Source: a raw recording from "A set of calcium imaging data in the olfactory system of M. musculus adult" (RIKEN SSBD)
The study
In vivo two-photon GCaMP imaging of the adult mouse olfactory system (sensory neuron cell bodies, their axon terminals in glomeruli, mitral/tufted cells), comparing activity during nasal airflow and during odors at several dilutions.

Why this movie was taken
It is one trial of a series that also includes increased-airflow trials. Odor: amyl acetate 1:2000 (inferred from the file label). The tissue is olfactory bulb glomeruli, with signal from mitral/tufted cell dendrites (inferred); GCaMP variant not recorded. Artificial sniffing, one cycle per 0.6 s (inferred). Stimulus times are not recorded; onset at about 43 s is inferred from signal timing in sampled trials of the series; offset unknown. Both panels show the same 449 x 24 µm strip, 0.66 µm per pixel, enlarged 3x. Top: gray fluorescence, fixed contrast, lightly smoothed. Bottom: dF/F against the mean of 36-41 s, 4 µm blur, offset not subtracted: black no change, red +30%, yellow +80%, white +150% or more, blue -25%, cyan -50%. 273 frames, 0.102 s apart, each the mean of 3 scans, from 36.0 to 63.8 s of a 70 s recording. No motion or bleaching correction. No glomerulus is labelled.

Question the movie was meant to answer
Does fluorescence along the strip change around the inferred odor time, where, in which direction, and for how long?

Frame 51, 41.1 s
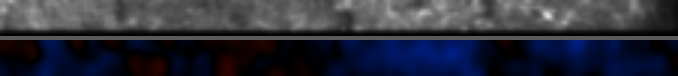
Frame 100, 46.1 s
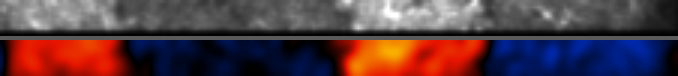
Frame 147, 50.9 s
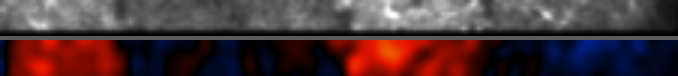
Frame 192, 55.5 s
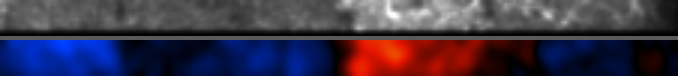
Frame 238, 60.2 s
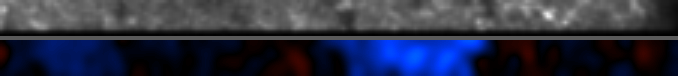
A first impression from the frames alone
Suppression starts and ends in the same sniff as excitation, suggesting odor could block airflow drive at the receptor. Seen: these tufts are well below their mean at 43.1 s, when the pre-odor rhythm predicts a crest near 43.2 s and the opposite end is just starting to rise. By 55.8 s they are strongly elevated while the opposite end is suppressed. The glomerulus between the gaps is not yet active at the start and still cycles as suppression lifts. Inference: lateral inhibition should follow excitation by at least a synaptic step, whereas an odorant that antagonises or closes sensory-neuron channels opened by airflow would act with odor arrival and lift with odor removal. At 0.1 s sampling, fast inhibition from the opposite end or glomeruli outside the strip remains possible.

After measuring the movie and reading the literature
Odor dampens one glomerulus within a single sniff
In one trial, when the odor starts, one patch of the smell-processing area dims within the same sniff in which another lights up, yet it keeps pulsing with each sniff at over 80% of its usual size, so its airflow signal is turned down rather than blocked, and the movie cannot say whether this happens in the nose or in the brain.

The tests that would settle the cause cannot be run on this material: there is one odor trial, one airflow control, no flow or odor trace, and no sensory-neuron recording.

Before the odor, the tufts past the second gap (G4) and the neighbouring glomerulus (G3) brighten with every sniff, about 0.6 s apart, while the opposite end (G1) pulses more weakly. The first reader saw that G4's suppression starts and ends in the same sniffs as G1's excitation. That holds for the one onset and one offset. The crest due at 43.24 s is missing, below all 12 earlier cycles, in 12 of 12 blocks of G4. At the end G1 misses its rise and G4 lifts within one frame, while G3 is still cycling.

Two details change the picture. First, G3 is suppressed in the opening sniff as early as G4, and only then becomes excited. Second, G4 never loses its airflow rhythm: amplitude drops 17% early in the odor and 8% later, with timing almost kept. The same measurement finds real loss of rhythm in G1 and G3 after the odor. The suppression also relaxes by about 70% during the odor and ends in an overshoot. The odor turns this signal down and does not block it.

The order of events does not reveal the cause. Fitted onset puts G4 about 30 ms after G1, not distinguishable from zero; fitted offset puts G4's lift about 50 ms before G1's fall. The second goes against simple inhibition from G1, although calcium decay can delay a visible fall and glomeruli outside the strip are unseen. G4 mirrors G1's mean (r = -0.97), but this fails after detrending within the odor. Mean and amplitude scale together, as a weakened receptor drive would predict, yet inhibition can do the same, and the airflow trial shows a similar relation without odor. A small flow drop remains possible, because more flow moves G3 and G4 the opposite way; a flow-sensitive stretch that rises in 5 of 5 blocks with more flow barely moves during odor, which argues weakly against it.

The nearest paper opened, PMC8059884, already shows suppressed tufts with reduced glutamate input and lists receptor inhibition among the causes. PMC8578712 shows tuft suppression surviving GABA-B block but not glutamate-receptor block. What remains new is the same-sniff timing with a preserved airflow rhythm in one glomerulus. The probable source paper and Inagaki et al. 2020 could not be opened. The decisive test is terminal and soma imaging of this glomerulus with a flow record.

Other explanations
1. Receptor-level reduction of G4's sensory neurons by amyl acetate (antagonism or inverse agonism), about 33%.
FOR: onset and offset within one frame of excitation; lift at offset not later than G1's fall; mean and sniff amplitude change together (slope 0.38, r = 0.93), as if one drive were scaled; the overshoot could be recovery from adaptation, since G4 undershoots after the airflow step. Receptor inhibition is one cause named in PMC8059884.
AGAINST: only 17% of the rhythm is lost, so no block; G3 would need the same effect at its own receptor and then excitation; suppression relaxes by about 70% while odor excitation continues. Inhibition can also scale gain, and the airflow trial shows a similar mean-amplitude relation without odor (r = 0.68), so that relation does not decide.

2. A small drop in effective nasal airflow while the odor line is on, about 12%.
FOR: G3 and G4 move opposite to the flow-increase trial, at about the same clock times and with a mirror-image rebound.
AGAINST: the flow-sensitive stretch x 132-192 rises in 5 of 5 blocks with more flow (median +0.20) but barely moves during odor (median -0.014, 4 of 5 slightly negative). It may lie near its floor and may receive light from neighbours. No flow trace exists.

3. Presynaptic GABA-B inhibition of G4 terminals, about 5%. Tuft suppression persists with GABA-B block in PMC8578712.

4. Motion, detector droop or display, below 5%.

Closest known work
Nearest opened: PMC8059884, glutamate and calcium imaged together in mitral/tufted tufts. Same: odor suppression of ongoing tuft activity, with receptor inhibition, sensory adaptation or loss of external tufted drive named as causes. Left as new here: only the timing (suppression and release in the same sniff as excitation elsewhere) and the preserved, slightly smaller airflow rhythm, in one trial.

PMC8578712 (opened): tuft suppression persists under GABA-B block and is eliminated by added NBQX/APV, nearly the test the first reader proposed. Differs: glutamate block also removes sensory drive (inference), so a peripheral origin is not excluded.

PMC7335155 (opened): antagonism between odors in sensory somata and terminals. Differs: mixtures, not odor against airflow.

PMC6597857 (opened): sniff-linked suppression in mitral/tufted cells and in a few sensory-axon glomeruli. Differs: 0.25 Hz inhalations.

PMC7378796 (opened): sniff-locking, with a GCaMP lag of about 75-100 ms. Background.

PMC13116878 (opened): basal glomerular map partly driven by airflow, allowing graded decreases to odor. Differs: slow imaging, no mechanism test.

Not openable: PMC7443284 and PMC4299258. Inagaki et al. 2020 and Economo et al. 2016 were seen only as citations.

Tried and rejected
- Frame 43.1 s as proof of suppression: near the normal trough, 0 of 12 blocks significant. The missing crest at 43.24 s is the real evidence.
- 'Odor blocks airflow drive': rhythm amplitude falls only 17%, while the same measure detects 61-76% losses elsewhere.
- G1-G4 anticorrelation as proof of lateral inhibition: it fails after detrending within the odor.
- Overshoot as proof of disinhibition: a mirror-image rebound follows an airflow step without odor.
- Fitted onset lags as proof of order: about +30 ms at onset and about -50 ms at offset, opposite signs, single events, model-dependent, below one 0.1 s frame.
- Detector droop, motion, saturation and repeated frames.
- The first motion script failed and was rerun.

